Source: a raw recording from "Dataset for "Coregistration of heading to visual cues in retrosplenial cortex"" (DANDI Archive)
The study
The authors image calcium activity in posterior dysgranular retrosplenial cortex of awake, head-fixed mice inside a round, air-floated chamber with visual cues on its wall, and ask how this cortex aligns the sense of heading with visual landmarks. Local excitatory neurons or incoming axons are imaged.

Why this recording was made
It is one of many, from a set on axons arriving from the anterodorsal thalamic nucleus. Male mouse SKKS094 (Slc17a7-Cre) received AAV-Syn-GCaMP6s in that nucleus; stray labelled cell bodies or dendrites may also show. Brightening reports calcium rises from firing. A motor turns the chamber, wall and floor, around the mouse; this is the first rotation block, lit according to the protocol. Heading relative to the chamber starts at 264 degrees; full turns end at 19.6, 38.2 and 57.5 s. Cue positions are not recorded. Left: two-photon fluorescence. Right: dF/F against each pixel's 25th percentile. The clip covers 0 to 59.6 s in 150 frames, each averaging four raw frames (about 0.4 s; the file's stated rate differs). Pixels are 1.09 µm. Sideways motion was corrected; focus shifts remain and can change the whole field suddenly. It is an unselected excerpt and may be uneventful.

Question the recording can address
Does the labelled processes' fluorescence change as the chamber turns, and if so where, when and with what relation to heading?

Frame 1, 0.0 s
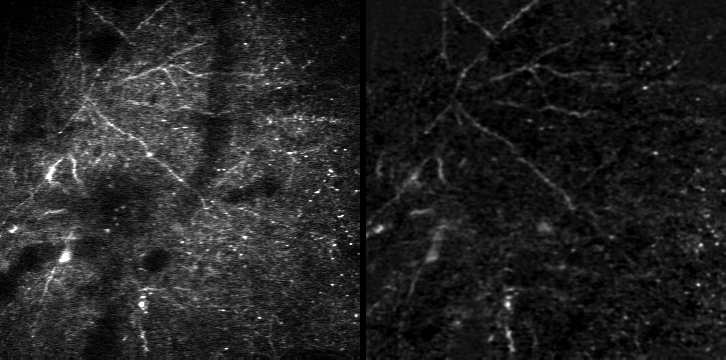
Axons from the anterodorsal thalamic nucleus bring a heading signal into this patch of retrosplenial cortex. In other work, many neurons there are head direction cells, each firing most around one preferred heading, driven by vestibular and other self-motion input and anchored by landmarks. GCaMP6s brightens as firing lets calcium into their boutons, and it decays over a second or more, so the signal trails firing. The motor turns mouse-surrounding wall and cues at roughly 19 degrees per second while the head stays fixed. Vestibular cues are therefore absent, and a bouton that follows visual heading should brighten once per turn, at the same heading in all three.

At the start, heading 264 degrees, the fine puncta scattered through the neuropil, densest on the side away from the thick processes, are probably thalamic boutons, and a few already stand above baseline. The long branching processes are also modestly raised along much of their length. Their calibre and forking suggest dendrites of stray labelled neurons, though thicker axon branches are possible. Dark bands and gaps are probably blood vessels and unlabelled cell bodies. One frame cannot separate activity from a slightly different focal depth, which could raise whole branches together, so heading tuning remains untested.

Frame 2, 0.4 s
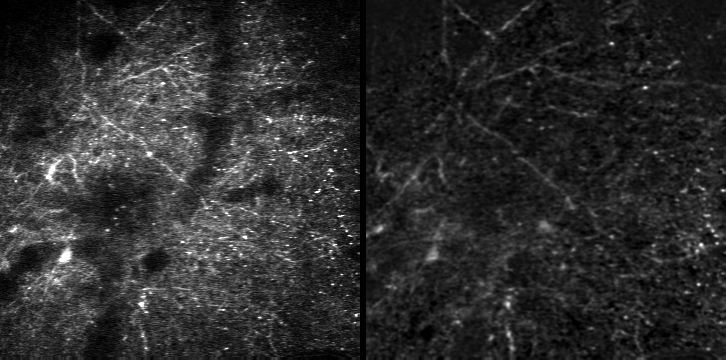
The stray dendrites that are bright at the start are probably losing calcium while the neuropil around them brightens. The long branching process keeps its path, but its contrast falls by about a quarter in 0.4 s, and its upper fork becomes harder to trace as the background rises. The neuropil beside it gains nearly a fifth, which broad axonal firing early in the turn could produce. Part may be start-up of the recording, since two others of this set that begin at their first raw frame also brighten there, by 12 to 15%. A jump in depth is unlikely, because the vessel shadows and the small puncta lying in the dark gap keep their places and pattern.

Some puncta on the side away from the thick processes now stand further above baseline. They could be thalamic boutons starting to fire, but they cannot yet be separated from the general rise. The chamber has turned only about 7 to 8 degrees, too little to test heading tuning.

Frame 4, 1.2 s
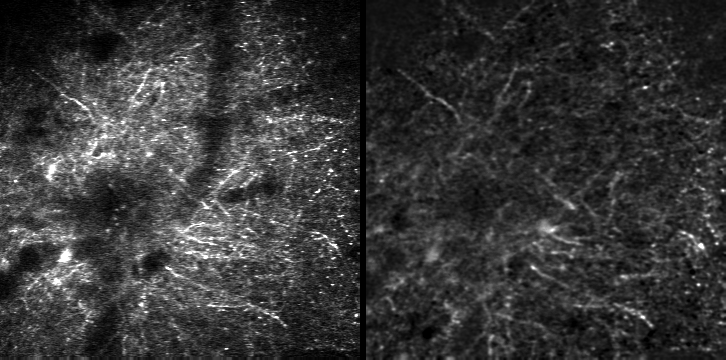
Different stray dendrites brighten as the first ones fade, most likely sparse dendritic calcium events seen at nearly one depth. The long branch keeps losing signal in place, to about two thirds of its starting contrast by 1.2 s. Over the same 0.8 s a fan of thin branches beside the unlabelled gaps roughly doubles in brightness, a rise GCaMP6s can follow. In visual cortex, branches of one apical tuft nearly always brighten together (PMC6974354), so limbs that rise in step probably belong to one neuron. Vessel shadows and the puncta in the dark gap hold their places, which argues against a large depth change, although a slight drift remains possible.

The neuropil now stands about 40% above its first-frame level, and a few puncta on the side away from the thick processes remain raised throughout. Broad thalamic input could contribute to both. The chamber has turned only about 24 degrees since the start, so heading tuning remains untested.

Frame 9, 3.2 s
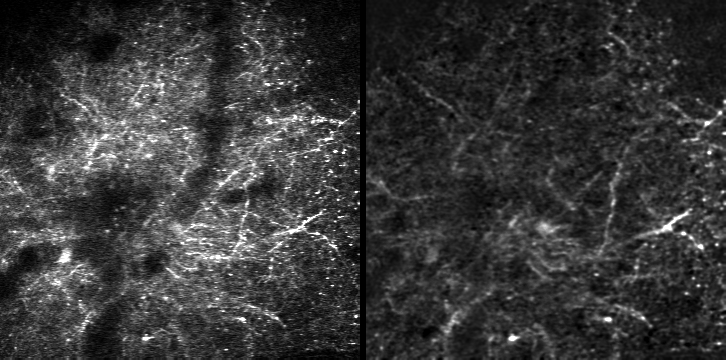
Several stray dendrites fire or recover on their own schedules, so the labelled tissue is best read as many independently active processes. The fan of branches beside the unlabelled gap peaks at 1.6 s and then fades in place. A long, beaded process across the vessel more than doubles in contrast between 0.8 and 3.2 s along an unchanged course, as continuing calcium entry would produce.

A forked process with a bright node lights up by 2.8 s and is stronger at 3.2 s, a rise typical of GCaMP6s. One of its limbs is blurred, probably because it runs obliquely to the plane. A compact bright spot farther off appears at about the same time.

Processes and puncta at the edge nearest the fork brighten progressively, and a row of puncta on that side brightens at 3.2 s. Thalamic boutons firing could contribute, but a spiny dendrite could look similar. The chamber has turned only about 60 degrees, so heading tuning awaits repeat turns.

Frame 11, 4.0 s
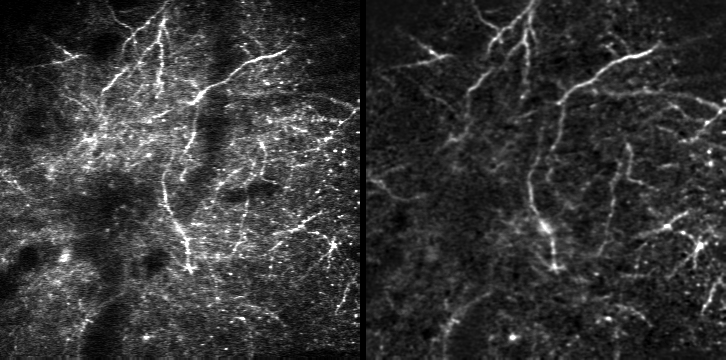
A stray neuron, or several together, probably has a large dendritic calcium event. A long branch running beside the large vessel and a separate arbor at the tissue edge are both faint at 3.6 s and bright by 4.0 s, with the edge arbor rising about tenfold over two frames along the same lines. This branch takes a different course from the one that faded in the first second, so it is probably another dendrite. The glow on its path was visible before it lit up. Puncta, gaps and vessel shadows hold their places through the jump, so calcium entry explains it better than a new plane. The bright fork dims meanwhile, while a star-like branch point beside it brightens and the beaded process weakens.

The recorded heading nearly stalls here, moving only 10 degrees between 3.0 and 4.5 s instead of about 29, so a jolt or changed visual motion might have roused the mouse.

Thalamic boutons show no separable response. The chamber has turned about 66 degrees, so tuning awaits repeat turns.

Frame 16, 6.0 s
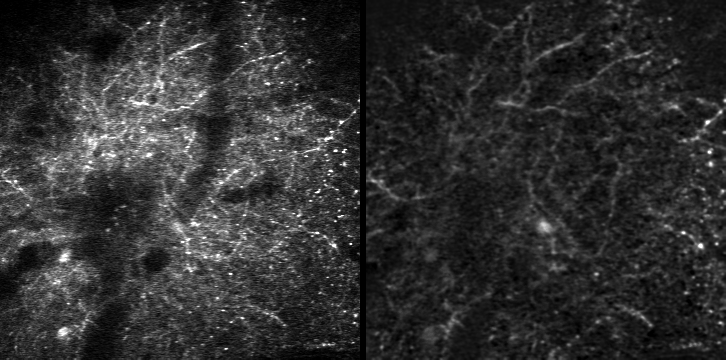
Calcium is probably clearing from the dendrites that fired at 4.0 s. The edge arbor and the long branch dim along unchanged paths, the arbor with a time constant of about 1.7 s, as GCaMP6s decay predicts. A crooked process beside the long branch's bend and an oblique branch near the vessel brighten from about 5.2 s as it fades, so other dendrites become active in turn. The star-like branch point also loses its arms. The glow on the long branch outlasts its thin limbs, perhaps because it is a thicker, partly out-of-focus structure.

A compact spot near the lower vessel is bright in fluorescence but hardly in dF/F, so it is bright through most of the recording and serves as a fixed landmark. A beaded row at the lower edge has become visible since 4.4 s, possibly a thalamic axon starting to fire.

Several puncta and a beaded process at the edge opposite the unlabelled gaps stay raised throughout. They could be active thalamic boutons, but after about 100 degrees of rotation, tuning is untested.

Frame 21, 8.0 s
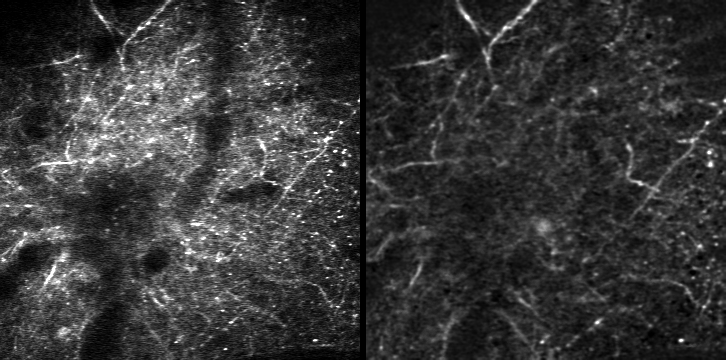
A new set of stray dendrites lights up after a quiet interval. From 6.0 to 7.2 s the earlier arbors fade towards baseline, as decaying calcium would. Within the next 0.8 s a thick fork at the tissue edge, an angled process beside the large vessel shadow and a process by the unlabelled gap brighten together, the fork rising from near baseline to its peak in two frames. The pattern of fixed puncta and vessel shadows does not change, so synchronous calcium entry is the likelier cause. Their simultaneous rise suggests one neuron or cells sharing input.

The neuropil also brightens over this second, which could reflect a broad increase in axonal firing, or arousal.

A long straight branch at the edge runs past the raised puncta there, so some of those bright points may belong to a dendrite. The other neighbouring puncta stay raised throughout, showing no clear response. After about 139 degrees, heading tuning remains untested.

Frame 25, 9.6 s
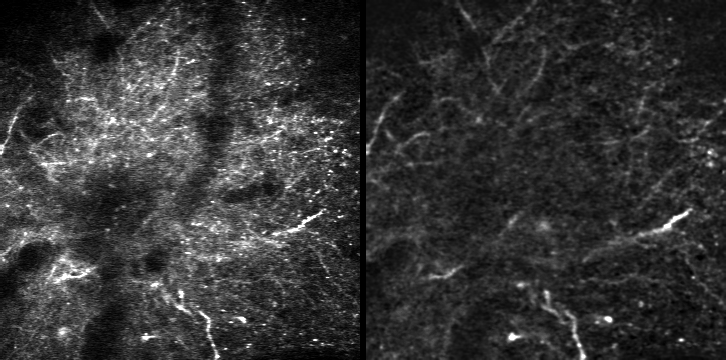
The bright fork of 3.2 s lights up again, so one stray dendrite appears to have fired a second time. Its node and sharp outer tip return at the same place, rising from near baseline at 8.0 s to almost full brightness by 8.8 s and staying bright to 9.6 s. Its blurred tail probably lies obliquely to the plane. Calcium entry fits the fast rise better than a depth change, because nearby structures keep their own courses.

The thick fork at the tissue edge meanwhile fades with a time constant of about 1.7 s, and the long straight branch dims more slowly. A crooked, knobbed branch at the lower edge and two compact spots brighten by 8.8 s, and a process at the far edge emerges by 9.6 s. Different dendrites are thus at different phases of rise and decay.

A few edge puncta stay raised without a clear response after about 170 degrees, so heading tuning remains untested.

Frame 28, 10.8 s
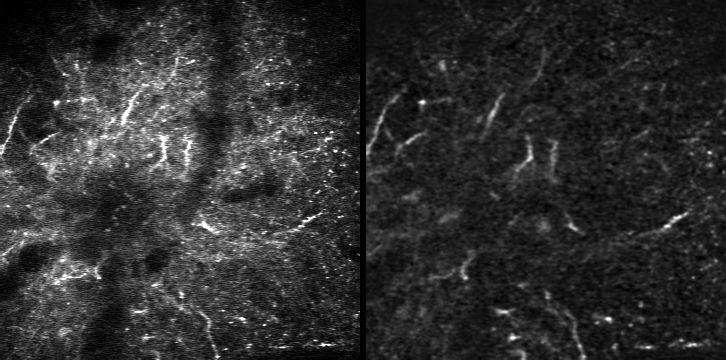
Another group of stray dendrites becomes active while the fork's calcium clears. From near baseline at 9.6 s, a pair of short processes beside the large vessel rises to almost full brightness by 10.4 s, with a thicker segment farther up and rods near the lower edge. They peak together at about 10.8 s, in 0.8 to 1.2 s, as GCaMP6s would report a shared burst. Their short lengths suggest branches that cross the plane obliquely. Fixed puncta and vessel shadows do not change, so a step to another depth is unlikely.

The forked process dims in place with a time constant of about 1.8 s, its sharp tip outlasting the blurred tail, as decaying calcium would produce.

The beaded row at the lower edge brightens again by 10.4 s. If it is a thalamic axon, it has now been active at two headings about 115 degrees apart. Several edge puncta fall towards baseline together with the neuropil, so they show no separate response. After about 193 degrees, heading tuning remains untested.

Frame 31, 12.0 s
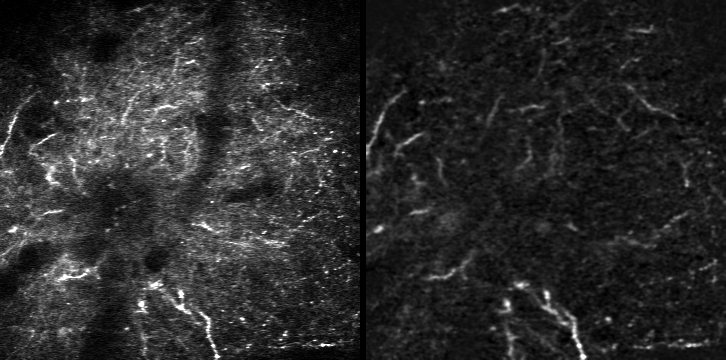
The branch at the lower edge probably fires again before its first calcium rise has cleared. Its contrast falls by about half from 9.6 to 11.2 s, then doubles within 0.4 s and stays high at 12.0 s, with the same knobbed outline throughout. That saw-tooth is what two bursts of spikes would produce in one dendrite, and it needs no change of depth. A process beyond the large vessel also becomes one continuous line over this interval, and a few segments near the vessel brighten.

The pair beside the large vessel fades in place to about half by 12.0 s, and the forked process continues its decay. These opposite changes in neighbouring structures show that the dendrites vary independently.

The neuropil keeps declining from its high level of the first ten seconds. Scattered puncta, possible thalamic boutons, show no separable response apart from the lower row, which stays raised. After about 216 degrees, heading tuning remains untested.

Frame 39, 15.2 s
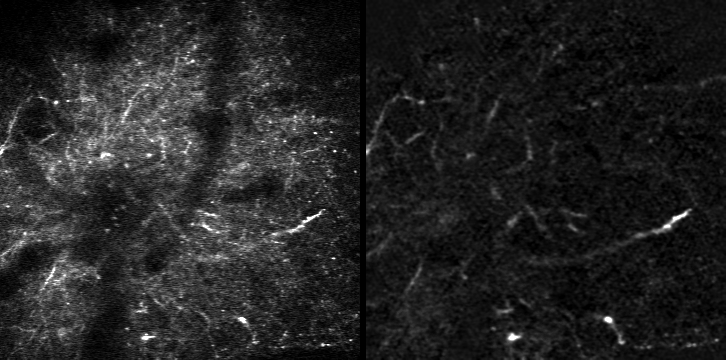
Stray dendrites that fired earlier fire again, one after another. The lower-edge branch decays with a time constant of about 1.9 s, and by 13.2 s most processes away from the gap side are near baseline. The pair beside the large vessel then returns by 14.0 s, about 3 s after its first event and in nearly the same shape, and fades again. By 14.8 s the long forked process and its two compact companion spots brighten once more, reaching a peak near 15.2 s. Its crisp tip and blurred tail match its form at 9.6 s, so this is the same dendrite in a new calcium event, not a new slice.

The row of puncta opposite the gap brightens briefly around 14.0 s. The beaded row at the lower edge, possibly a thalamic axon, persists with only modest dimming.

The pair has now been active at headings near 97 and 157 degrees, and the forked process at three widely separated headings, so neither shows one preferred direction within this turn. After about 277 degrees, tuning across turns remains untested.

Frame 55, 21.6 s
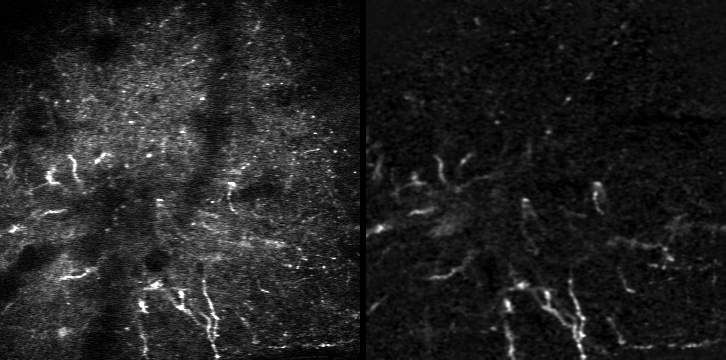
The same stray dendrites keep firing in separate bursts as the first turn ends. The long forked process fades by 17.2 s, slowly enough for calcium decay, then brightens again at 18.4 s with almost identical form. Its two compact companions return with it, and the pair near the large vessel peaks at about 18.8 s. Repetition of one exact shape in cells that also fire apart favours repeated calcium events at one depth.

An upright branch and a hooked process beside the vessel rise between about 19.2 and 20.0 s. By 21.2 s the knobbed branch at the lower edge fires again beside the upright one, while short segments around the central dark gap brighten.

The beaded lower row stays raised throughout, so a thalamic axon there would show no obvious heading preference. The first turn ends at 19.6 s. The pair has been active at headings of about 97, 157 and 250 degrees, which argues against one preferred heading, and matched headings in a second turn can now be compared.

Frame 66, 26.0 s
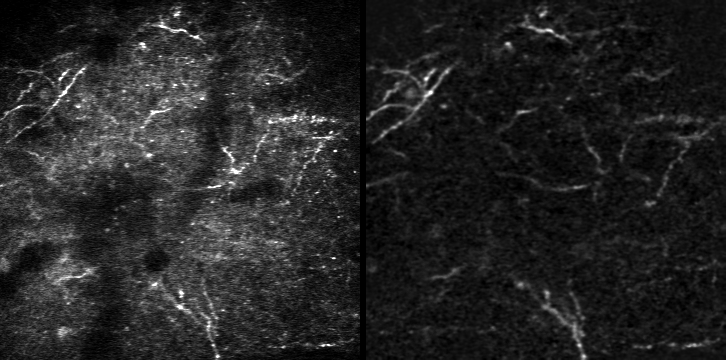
One set of dendrites clears its calcium and another fires. The lower-edge arbors decay in place to low levels by 24.4 s. A V-shaped process near the large vessel and segments at the gap-side edge brighten briefly at 22.4 s and fade, and many return by 26.0 s, as repeated short events would. Between 25.2 and 26.0 s parallel branches at the gap-side edge rise about fivefold, and the lower-edge branch fires again with them in nearly its earlier shape.

A round body among the gap-side branches, probably a stray labelled soma, is raised by about 23.6 to 25.2 s, before those branches light up. Somatic calcium entry could do this.

The row of puncta opposite the gap is bright from about 23.2 to 24.4 s and again at 26.0 s. It flanks a dim shaft, so it could be a spiny dendrite as well as a string of boutons. The lower beaded row stays raised. Heading at 26.0 s, about 30 degrees, matches 7.3 s of the first turn, when no comparable gap-side event occurred.

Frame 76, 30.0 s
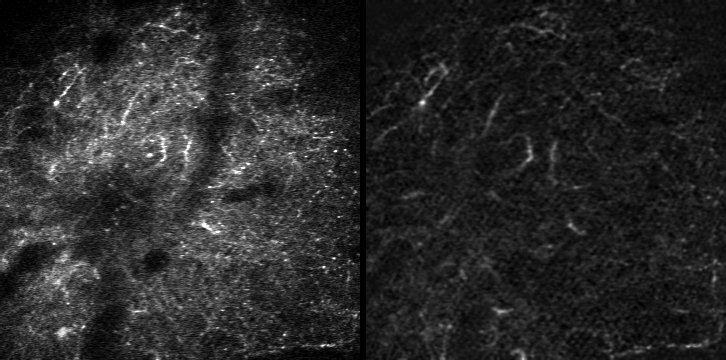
Dendritic calcium falls in most processes before a familiar pair fires again. The lower-edge arbor fades almost completely by 28.0 s, while the gap-side branches hold most of their brightness to 29.2 s, probably through continued firing, and then drop. The round body is no longer visible by 30.0 s. Over the last 0.8 s the two short segments beside the large vessel and an oblique one nearby return, in almost the same shape as at 10.8 s.

Heading is now about 106 degrees, close to the 97 degrees of that first event, so a response tied to heading deserves notice. The pair also fired at about 157 and 250 degrees in the first turn, however, so it has no single preferred direction, and this match may be chance.

The row of puncta opposite the gap weakens by 28.0 s. The lower beaded row stays raised, and a short stretch beside it brightens around 28.8 s.

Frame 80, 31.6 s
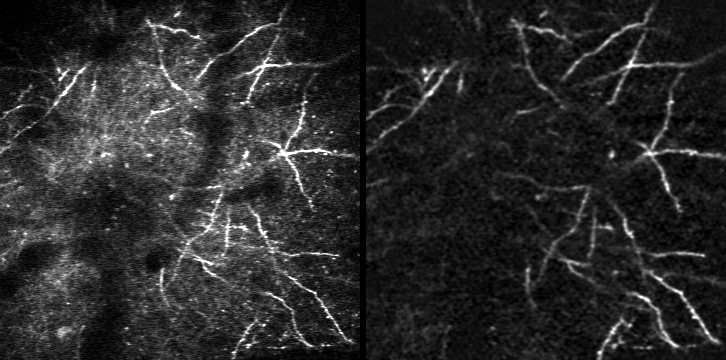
Many stray dendrites fire almost at once, the most widespread event so far. Little stands above baseline at 30.8 s. A star-like branch point and thin limbs appear faintly at 31.2 s, and within 0.4 s arbors on both sides of the large vessel are bright along those same lines. Roughly 4% of the field gains strongly in 0.8 s. The faint first outline, the fixed vessel shadows and the unchanged puncta in the dark gap favour synchronous calcium entry over a jump in depth. In visual cortex such tuft events span the whole tuft of a neuron (PMC6974354), so this one may involve one cell or a few.

Some fine puncta are harder to see beside the bright arbors, so a slight depth change could still contribute. The lower beaded row keeps its level through the burst.

Heading is about 136 degrees, as at 12.9 s in the first turn, when no such burst occurred. The event therefore shows no clear tie to heading.

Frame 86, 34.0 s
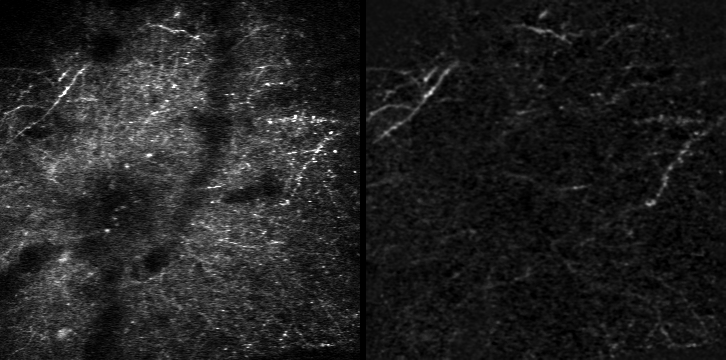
Calcium clears from the dendrites that fired together. From 32.0 to 33.6 s the star-like branch point and the arbors nearby dim in parallel along fixed outlines, with time constants of about 1.4 to 1.5 s. Those across the vessel take longer, about 2.3 s. Exponential decay without change of shape is what GCaMP6s predicts after a brief synchronous event. The fine puncta between the arbors become visible again as the glare falls.

The branches at the gap-side edge fade less, so they were probably still firing, or fired again.

By 34.0 s a beaded process near the former star brightens within 0.4 to 0.8 s along a course that was also bright at 26.0 s, and the row of puncta above it brightens with it. Thalamic axons are plausible, though a spiny dendrite could look alike. Heading is about 183 degrees, compared with about 31 degrees at 26.0 s. The same structures are thus active at two very different headings, which argues against a single preferred direction.

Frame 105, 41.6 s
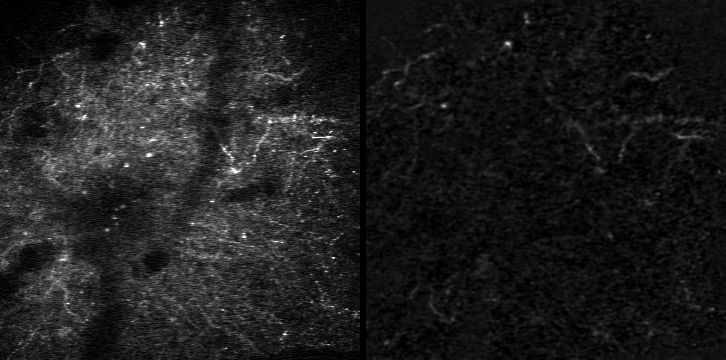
A further dendritic event arises at the gap-side edge and then clears. A thick branch rises about fivefold between 34.4 and 35.2 s, and several thinner branches and the V-shaped process beside the vessel brighten with it. These follow other paths than those bright at 34.0 s, so different dendrites are firing. The beaded process across the vessel meanwhile dims over about 1.2 s, as its calcium would.

The thick branch keeps its course and decays with a time constant of about 2.7 s, and most arbors are near baseline by 39.2 s. During this fall an oblique process among the lower branches brightens at about 37.2 s, and the V-shaped process dims, recovers at 37.6 s and appears again at 41.6 s. These are probably separate events in each.

The row of puncta weakens and then brightens at 40.4 s, heading about 307 degrees. It was dim at that heading in the second turn, around 21.7 s, and was bright at 34.0 s at another, so a heading preference remains unsupported.

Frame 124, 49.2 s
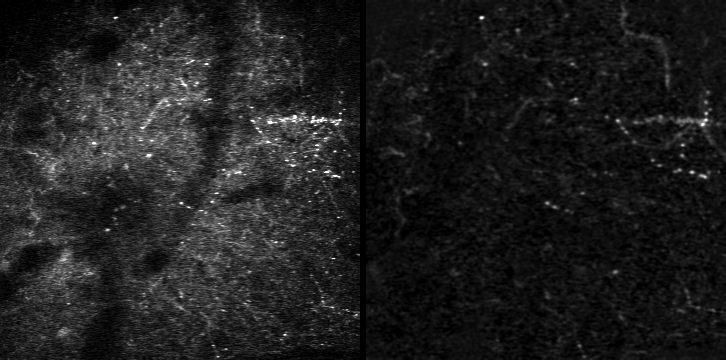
Thalamic axons are probably firing by 49.2 s, when bead-like puncta brighten along several strings on the side opposite the gap. Their single-file spacing suggests boutons along axons. They rise over about 1.2 s from little above background at 48.0 s, while the puncta in the dark gap and the vessel shadows stay unchanged, so this is the clearest axon-like calcium rise of the recording so far. The established row of puncta brightens with them, having also brightened more weakly near 46.4 s. An angled dendrite-like process rises at the same time.

Before this, the V-shaped process fades as short segments light up near the vessel at 44.0 s. By 45.6 s the knobbed lower-edge dendrite fires again, together with the process beyond the vessel that accompanied it at 12.0 s, and decays in place with a time constant of about 2 s.

Heading now roughly matches 11.3 and 30.1 s. No comparable strings lit up at those times, so heading tuning remains unsupported.

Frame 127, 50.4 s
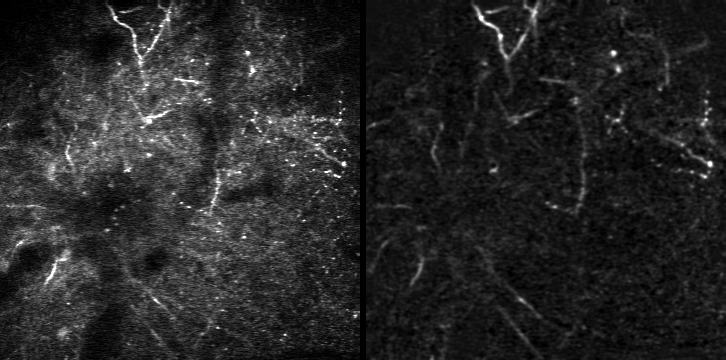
Another group of stray dendrites fires together. Most structures barely change up to 50.0 s. By 50.4 s a V-shaped dendrite at the tissue edge has risen about tenfold, and a long process along the large vessel, a branch point amid the neuropil and limbs beyond the gaps appear with it. Puncta throughout the field, including those in the dark gap, keep their places and pattern across this 0.4 s, so synchronous dendritic calcium entry is likelier than a new depth.

The bright row of puncta dims from 49.6 to 50.0 s, before the dendrites fire, while neighbouring beads hold. The pace suits GCaMP6s decay, and the different timing suggests that row and strings are separate processes.

Heading is about 129 degrees, close to the 136 degrees of the burst at 31.6 s. The dendrites involved are almost entirely different, however, and no burst of this size occurred at this heading in the first turn. Two similar headings in three turns may therefore be chance, or reflect arousal or a shared visual drive.

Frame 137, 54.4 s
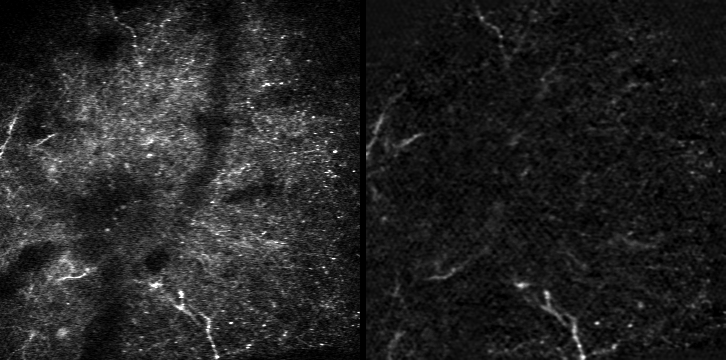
The dendritic event peaks near 50.8 s and then clears. The V-shaped dendrite and the process along the vessel decay in place with time constants of about 2.4 to 2.6 s. The angled dendrite opposite the gap climbs later, to 51.6 s, and then halves within 0.4 s, too fast for GCaMP6s. At 51.2 and 51.6 s the puncta in the dark gap and the texture across the field also change and then recover. The brain therefore probably moved briefly in depth here, which inflates or hides some processes in those frames, including several beads.

Once the depth recovers, a forked process at the gap-side edge brightens by 52.8 to 53.2 s, and from 53.6 s the knobbed lower-edge branch rises again, bright by 54.4 s in nearly its shape of 12.0 s. It fired at about 208 degrees this time, against about 46 degrees near 46 s and 110 to 120 degrees near 12 s, so it has no preferred heading.

Fine puncta, probably boutons, show little dF/F at 53.2 s.

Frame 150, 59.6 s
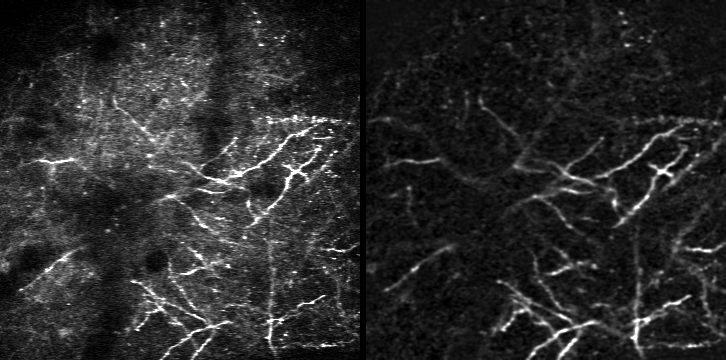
The recording ends as another large set of stray dendrites fires. The lower-edge branch fades by 56.0 s. By 57.2 s limbs around the lower vessel, including a hooked, knobbed process, rise about threefold and then dim over the next 2 s, as their calcium clears. The V-shaped process near the large vessel brightens again by 58.4 s. From 58.8 to 59.6 s arbors on both sides of the lower field rise from near baseline to the widest coverage since 31.6 s, along paths mostly not seen then. Puncta in the dark gap and the vessel shadows keep their places, which favours synchronous calcium entry over a new plane.

The row of puncta bordering the arbor also brightens by 59.6 s, at nearly its heading of 40.3 s, but it has brightened at many other headings. The lower beaded row, dim since about 40 s, rises again from 56.4 s.

Heading at the end matches 40.3 s, when the dendrites were quiet. Fluorescence changes throughout, but neither dendrites nor puncta repeat convincingly at one heading across these turns.

